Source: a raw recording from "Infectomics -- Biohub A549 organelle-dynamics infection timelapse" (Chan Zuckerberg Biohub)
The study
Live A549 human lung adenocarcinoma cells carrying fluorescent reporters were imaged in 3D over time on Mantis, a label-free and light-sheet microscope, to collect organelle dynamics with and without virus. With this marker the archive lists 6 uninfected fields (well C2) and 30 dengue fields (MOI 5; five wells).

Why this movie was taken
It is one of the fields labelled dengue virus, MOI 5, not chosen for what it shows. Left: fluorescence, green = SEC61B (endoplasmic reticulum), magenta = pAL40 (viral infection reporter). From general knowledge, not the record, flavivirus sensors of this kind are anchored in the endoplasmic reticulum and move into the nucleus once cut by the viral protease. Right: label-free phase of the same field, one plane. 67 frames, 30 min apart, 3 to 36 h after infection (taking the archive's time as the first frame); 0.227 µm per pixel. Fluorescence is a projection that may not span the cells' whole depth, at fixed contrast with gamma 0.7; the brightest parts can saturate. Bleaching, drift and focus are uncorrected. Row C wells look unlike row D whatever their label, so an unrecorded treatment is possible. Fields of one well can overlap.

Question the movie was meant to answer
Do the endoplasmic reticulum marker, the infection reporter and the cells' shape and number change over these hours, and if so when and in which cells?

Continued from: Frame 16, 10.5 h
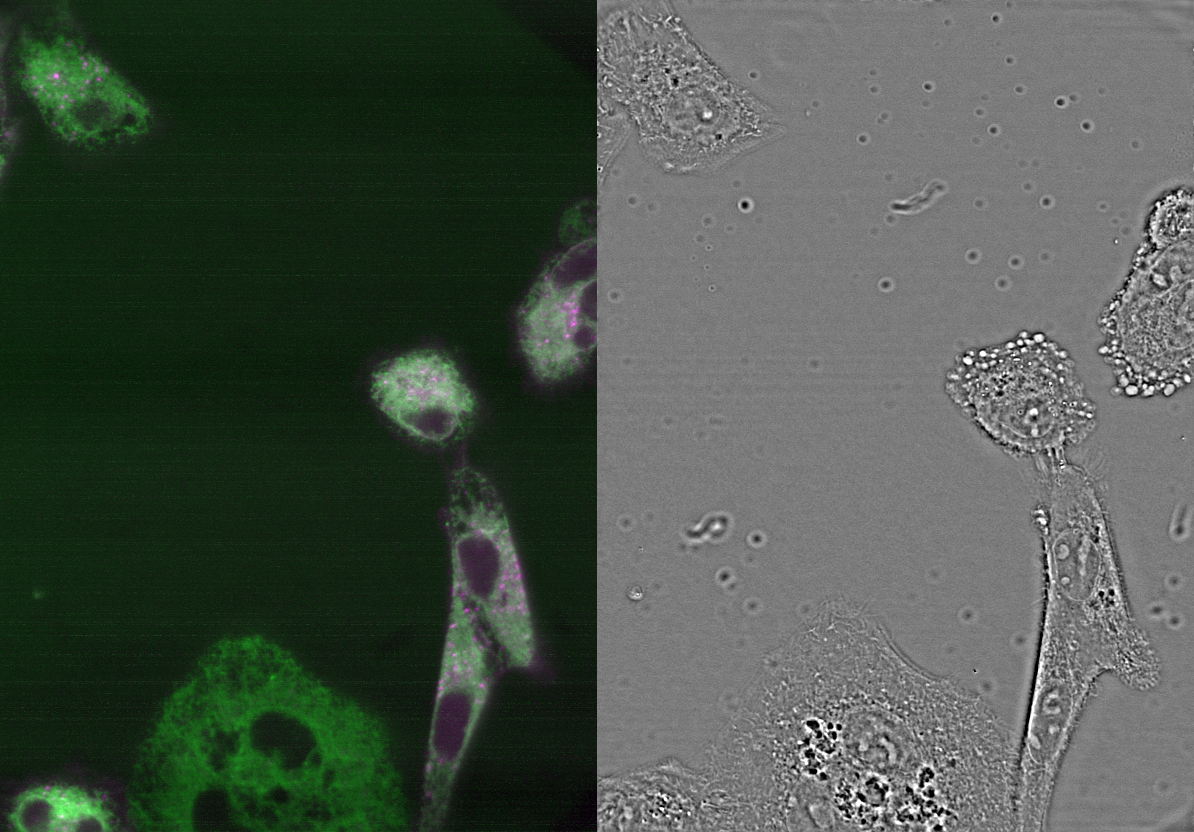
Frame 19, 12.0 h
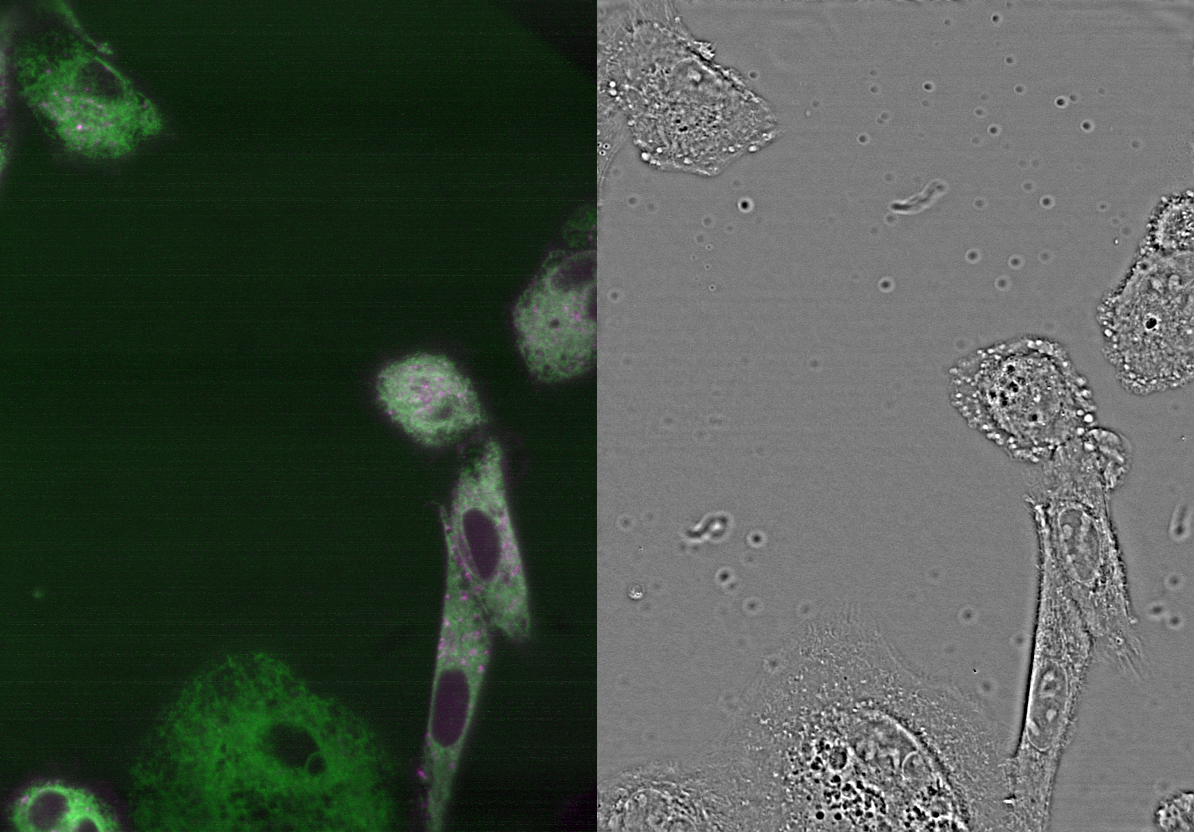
The lower cell of the former pair is now migrating back toward the upper cell, so the separation I was following has reversed. By 11.5 h it has replaced the strands between them with a broad ruffling front, which contains faint sensor but little SEC61B. ER then fills the cytoplasm behind the front, the nucleus shifts the same way and narrows, and the opposite end shrinks to retraction fibres by 12 h. This is whole-cell polarity, probably actin protrusion in front with contraction behind. The sensor-rich neighbour keeps sliding along its flank and may squeeze that nucleus.

The right-edge cell has lost most blebs by 11 h and then ruffles, while the triangular cell's margin blebs again at 11 h, so blebbing still comes and goes.

In the broad cell, SEC61B withdraws slightly from a thin, fibre-fringed margin as dark vesicles crowd the nucleus. ER now covers most of the upper cell's nucleus, through rounding or imaging depth.

Nuclear sensor shows no clear rise, so viral cleavage remains undetected.

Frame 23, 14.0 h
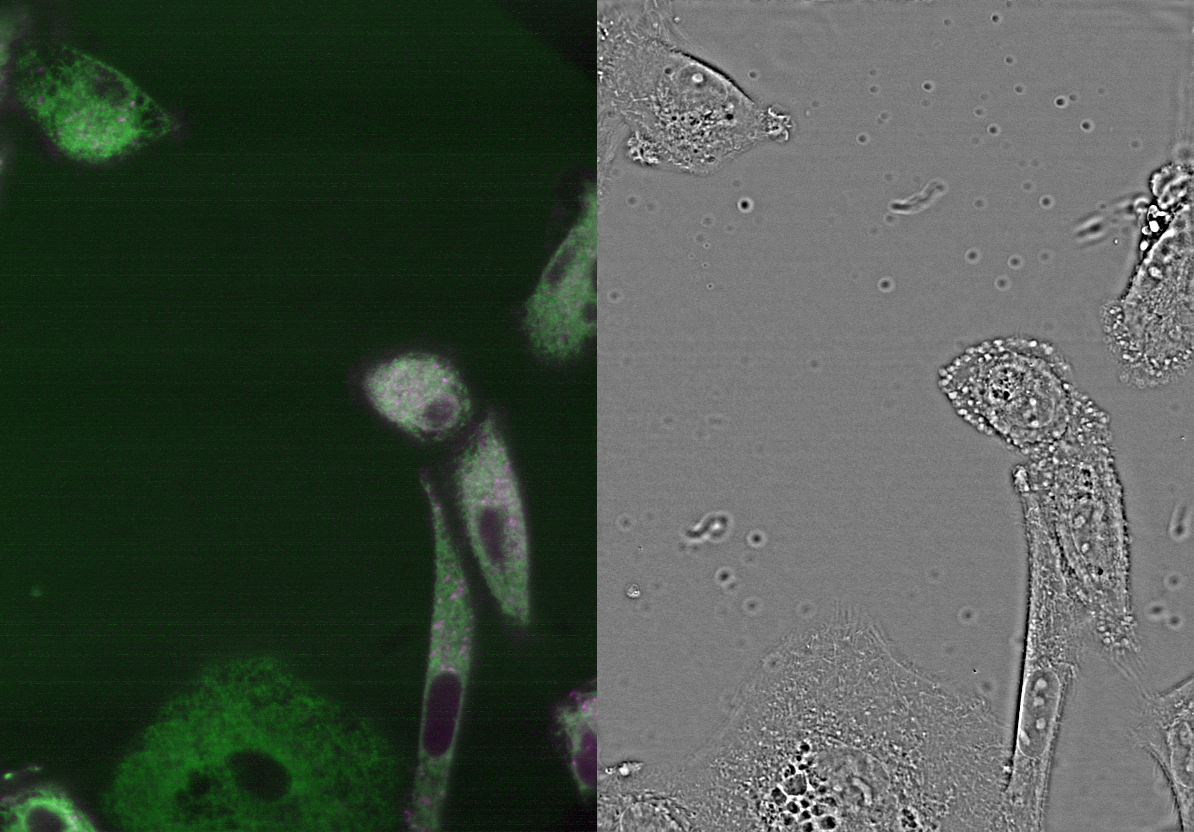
The small cell above the right-edge cell has probably died, the first likely death here. This is the SEC61B-poor cell whose coarse sensor puncta stood out from 3 h; the puncta became sparse as it sat rounded beside its neighbour. By 12.5 h it breaks into a cluster of rounded bodies with SEC61B in scattered clumps, and by 14 h the remains are collapsing. That fits apoptosis better than the reversible blebbing seen elsewhere, though its nucleus was not clearly followed. No sensor rise preceded it, so dengue cannot be named as the cause; its SEC61B-rich neighbour stays attached and intact.

The lower cell of the former pair has reached the upper cell, then blebs along its margin by 13.5 h, while the sensor-rich neighbour draws out a long thin tip as its nucleus stays back. ER intermittently covers the lower cell's nucleus, probably as its height changes.

In the broad cell, vacuoles enlarge beside the nucleus and now displace SEC61B, suggesting endolysosomal swelling or fusion. A sensor-rich cell crawls in at lower right behind an ER-poor front. Nuclear sensor shows no clear rise in the cells followed.

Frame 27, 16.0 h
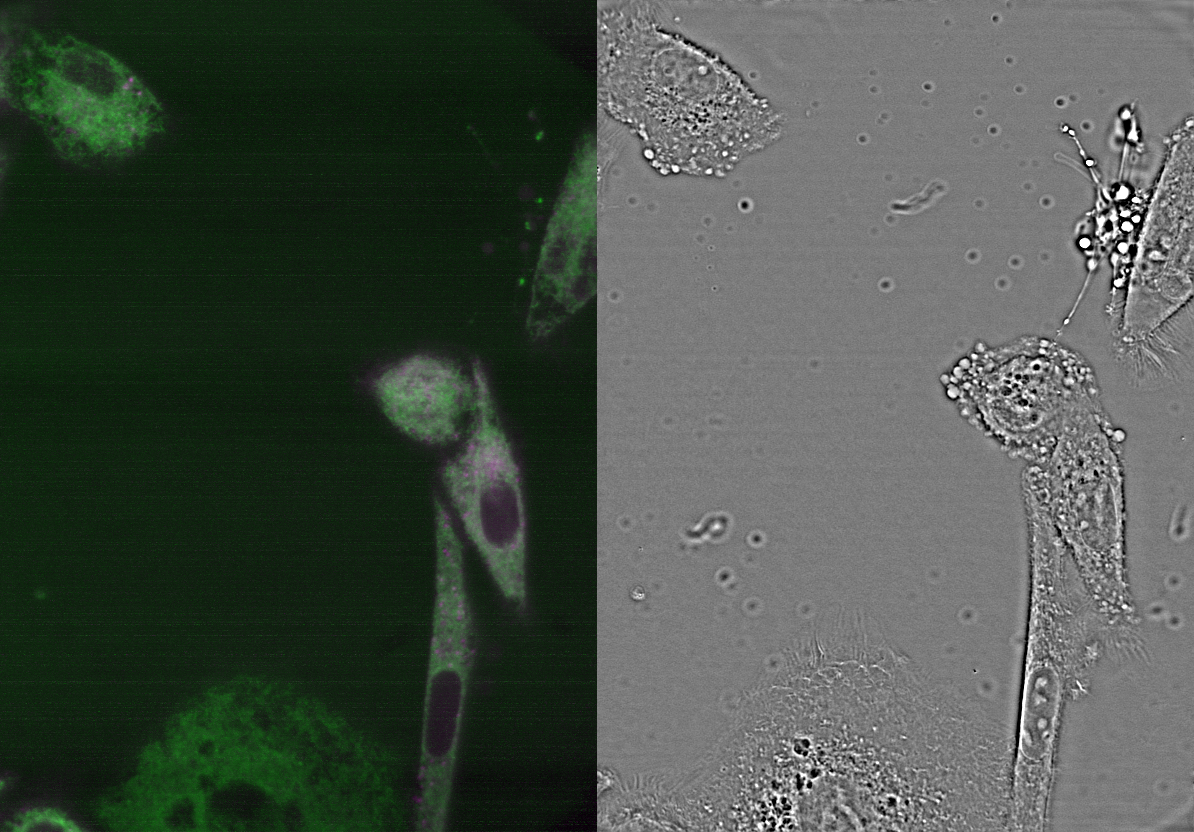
The dying cell beside the right-edge cell is breaking up further, which strengthens the case for apoptosis. From 14.5 h a spike projects from its remains, and by 16 h beaded strands radiate from a cluster of round bodies, with small SEC61B fragments nearby. They resemble the beads-on-a-string protrusions that shed apoptotic bodies in dying monocytes (PMC4490561), though some may be retraction fibres. The right-edge cell beside it does the opposite: its blebs are gone by 15 h and fine ER tubules fill its tapered, fibre-anchored end.

The lower cell of the former pair extends an ER-containing process along the upper cell, which still blebs, now with some larger blebs. The triangular cell blebs at 15 h, largely recovers by 15.5 h, and has blebs back along its lower edge by 16 h.

In the broad cell, the largest vacuoles shrink or disperse by 16 h, so the swelling was not a steady progression. Fission, emptying or focus could explain this. The lower-right newcomer has withdrawn. The lower cell's nucleus is clearer because less ER overlies it; nuclear sensor shows no clear rise.

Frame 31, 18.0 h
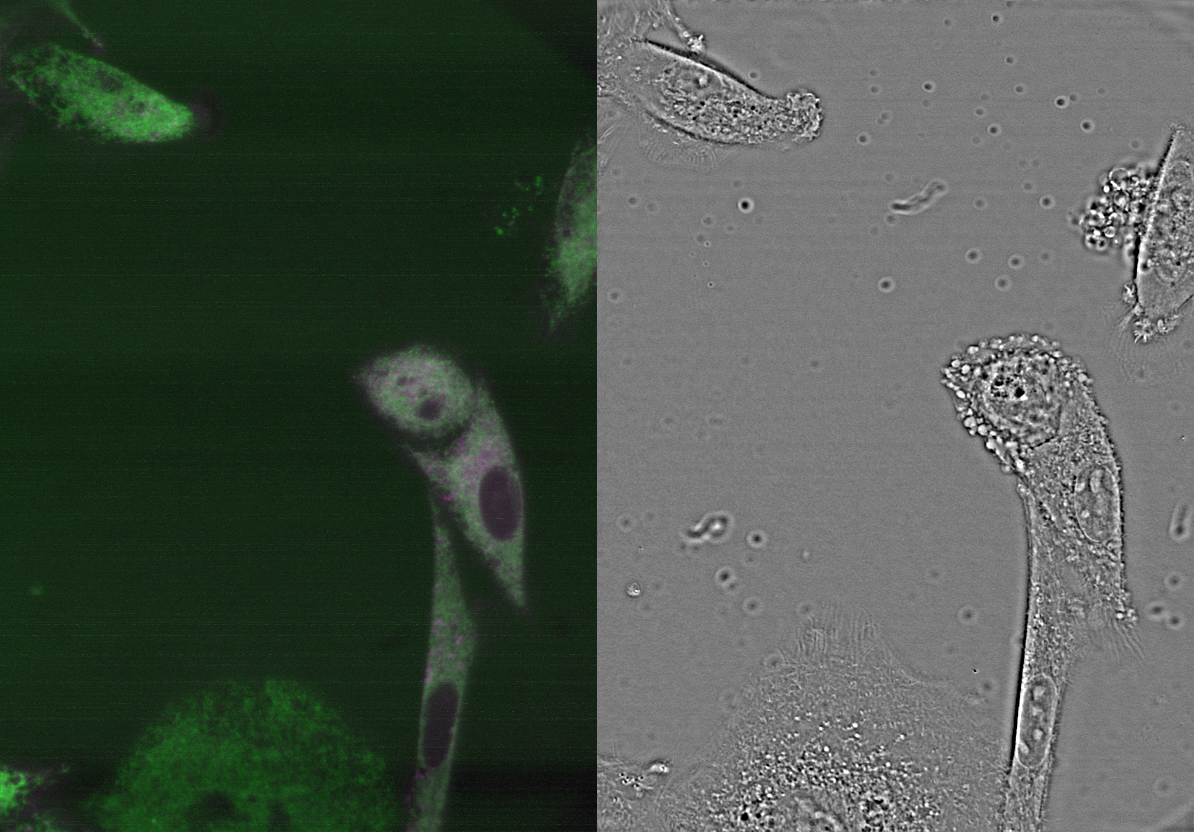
The triangular cell is switching between two shapes, which suggests its contractile machinery is reorganising rather than failing. By 16.5 h it loses its blebs and elongates, with a smooth, taut flank, SEC61B denser toward one end and an ER-poor ruffle beyond. At 17.5 h it broadens, blebs lightly and exposes its nucleus, then by 18 h it is elongated and ruffling again. Shifts between actin-driven ruffling and contractile blebbing could explain this.

The dead cell's remains lose their beaded strands by 17.5 h and become a low-contrast granular cluster. Breakdown of the apoptotic bodies, perhaps secondary necrosis, is plausible, though focus contributes; the right-edge cell beside it survives, ruffling again at its lower end.

The broad cell's body is leaving the field: its nucleus has shifted about 25 µm since 3 h and its ER edge about 11 µm, leaving a thin, fibre-fringed margin. Its large vacuoles therefore probably give way to small vesicles partly because they move out of view. The bright lower-left cell, resident since 3 h with two nuclei, also slips out.

In the upper cell, a SEC61B-poor gap opens by 18 h: a vacuole, or nucleus less covered by ER. Nuclear sensor shows no clear rise.

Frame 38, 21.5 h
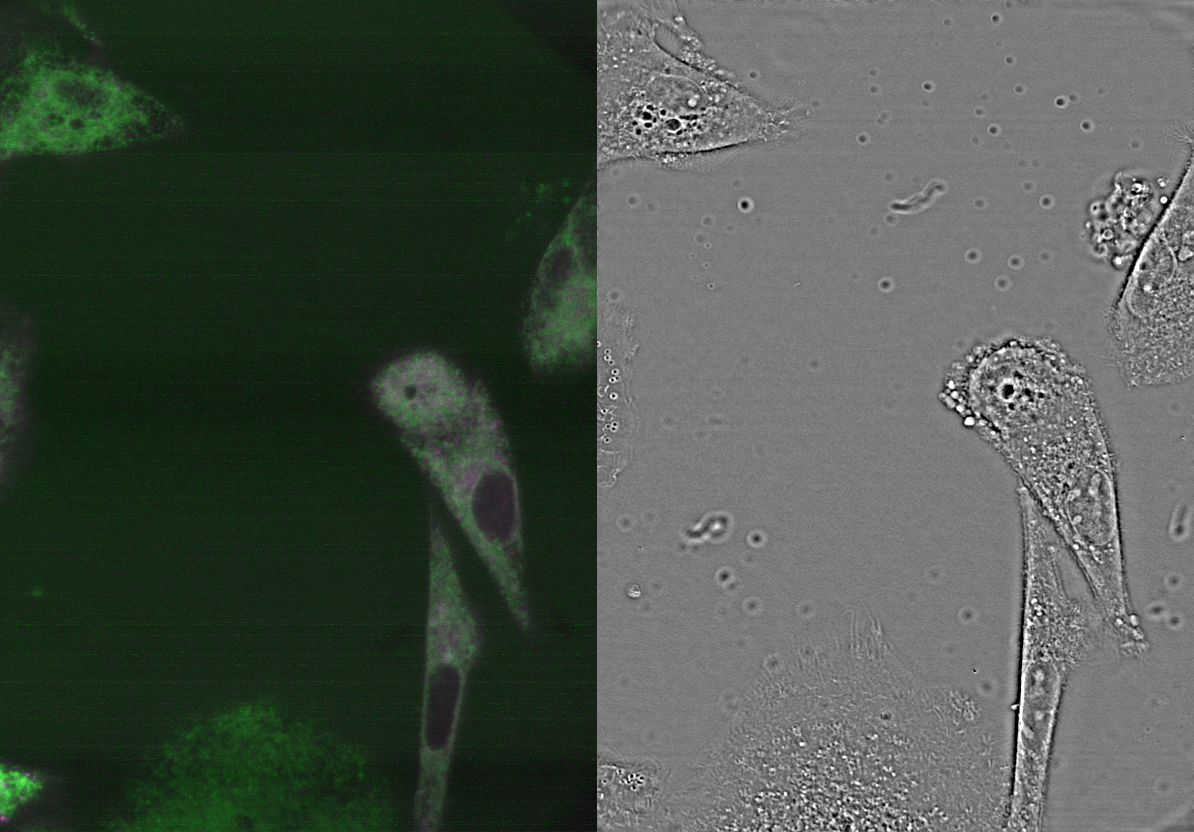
The triangular cell goes through another bleb cycle and then enters a more spread state. Blebs surround most of its margin by 19 h, but by 20 h they are almost gone, so the cortex has probably re-anchored. It then spreads around a clearer nucleus, and fine ER tubules reach into its tapered tip. One or two vacuoles already sit beside its nucleus at 18.5 to 19.5 h, while it is still blebbing, and they become a SEC61B-excluding cluster by 21 h. Flattening alone therefore cannot have revealed them; as in the broad cell, endolysosomes or macropinosomes are likely.

The right-edge cell turns its retracted lower end into a broad, smooth lamella filled with ER, while the dead cell's remains persist alongside. A new cell spreads in at the left edge behind an ER-poor margin.

The upper cell's larger SEC61B gap closes by 18.5 h. The small round hole remaining matches a phase-dark vacuole, favouring a vacuole for that gap only, and its blebs become fewer by 21.5 h.

The broad cell's ER edge barely moves here. Nuclear sensor in the lower cell is down to about a quarter of its 3 h level. Nuclei in an uninfected field dim comparably, so bleaching probably contributes and no cleavage signal is building.

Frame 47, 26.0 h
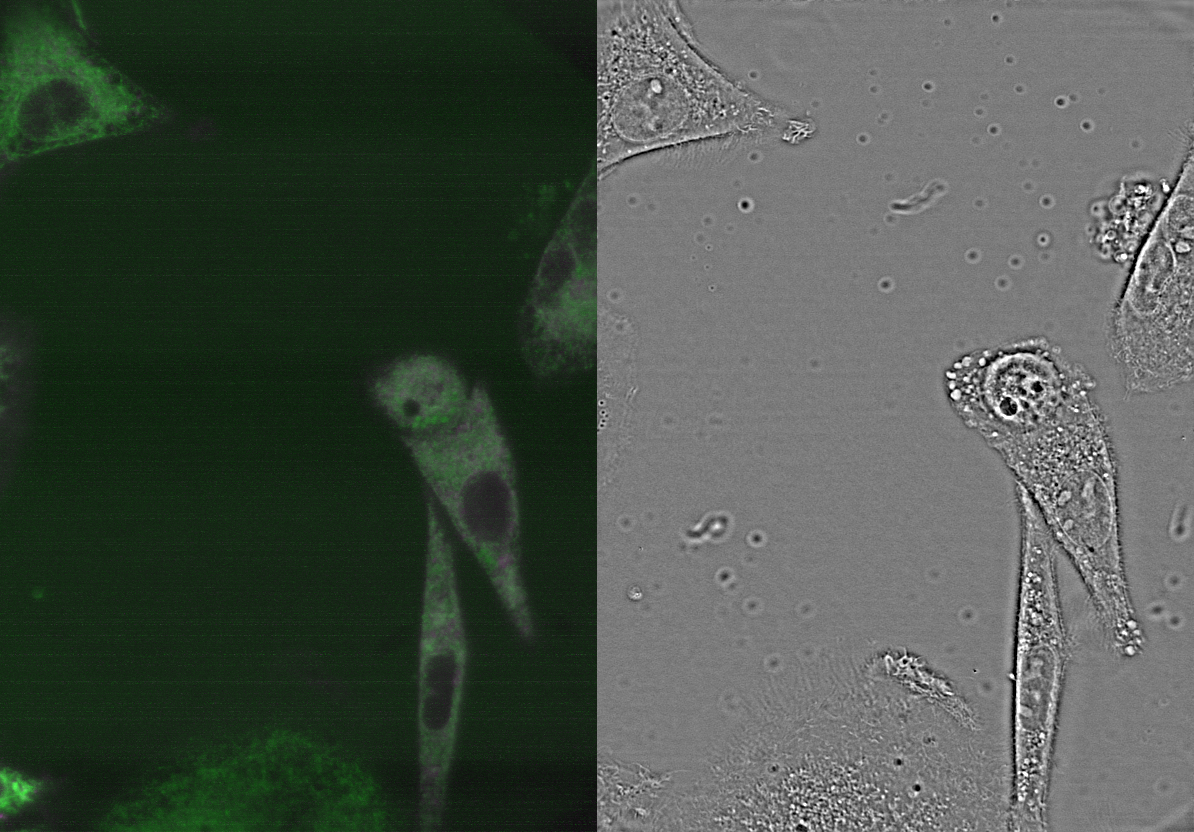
The triangular cell stays spread instead of returning to the bleb cycle, so its adhesions and cortex are probably holding. Its margin stays essentially bleb-free as small ER-poor ruffles come and go at the tip and lower edge. The vacuoles beside its nucleus shift toward the tip by 24 to 25 h, one leaving a clear SEC61B hole, and are inconspicuous by 26 h. Transport followed by emptying, fission or loss from focus is likely. The nucleus is now well exposed, with fine ER tubules around it.

The upper cell diverges: several phase-dark vacuoles gather within a sharp round outline, while SEC61B shows one definite hole and a denser arc below. It also starts to lose sensor faster than SEC61B: their ratio, steady until about 22.5 h, has fallen by roughly a fifth, while the lower cell touching it keeps its ratio. Shared bleaching cannot explain that, so leakage or sensor breakdown is possible; blebbing persists without collapse.

The broad cell raises ruffles at 22 h and 26 h that carry little ER, each probably a transient burst of actin assembly. The lower cell's nucleus broadens slightly, and the sensor-rich neighbour narrows as its side flap withdraws. Their nuclei show no sensor rise, so viral cleavage remains undetected.

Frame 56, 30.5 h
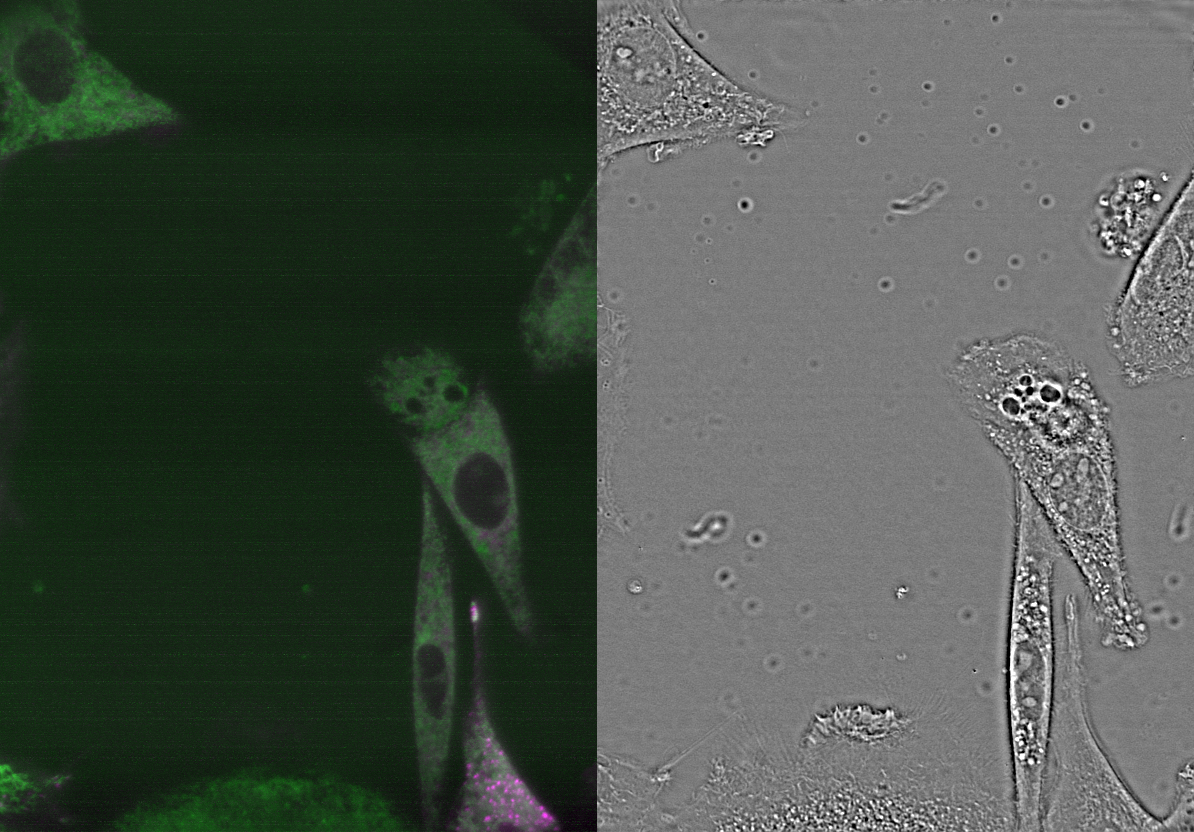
The upper cell recovers its margin while losing its sensor. By 30 h blebs give way on one side to a smooth, ER-poor lamella, its sharp round outline dissolves as the vacuoles separate and enlarge, and SEC61B shows several holes, one tightly rimmed. Its sensor-to-SEC61B ratio has meanwhile halved, with almost no change in the lower cell beside it, so the loss is this cell's own and is under way while it still spreads.

A new sensor-expressing cell crawls in between the sensor-rich neighbour and the lower cell, but this is no evidence of infection. Its ruffling front appears by 27.5 h and advances until 29 h. The tip then stalls as a bulb holding SEC61B and sensor on a thinning stalk, while the body behind it broadens, so the front may be becoming a tail. Its cytoplasm is crowded with sensor puncta, probably lysosomes or aggregates; its nucleus is not clearly in view.

The neighbour packs with refractile vesicles at both ends of its nucleus, which gains a SEC61B line by 30 h, probably an envelope fold. The broad cell's ER edge withdraws about 15 µm more as its body continues out of view. A process at the lower left briefly carries a bright SEC61B globule at 29.5 h. Visible nuclei show no sensor rise.

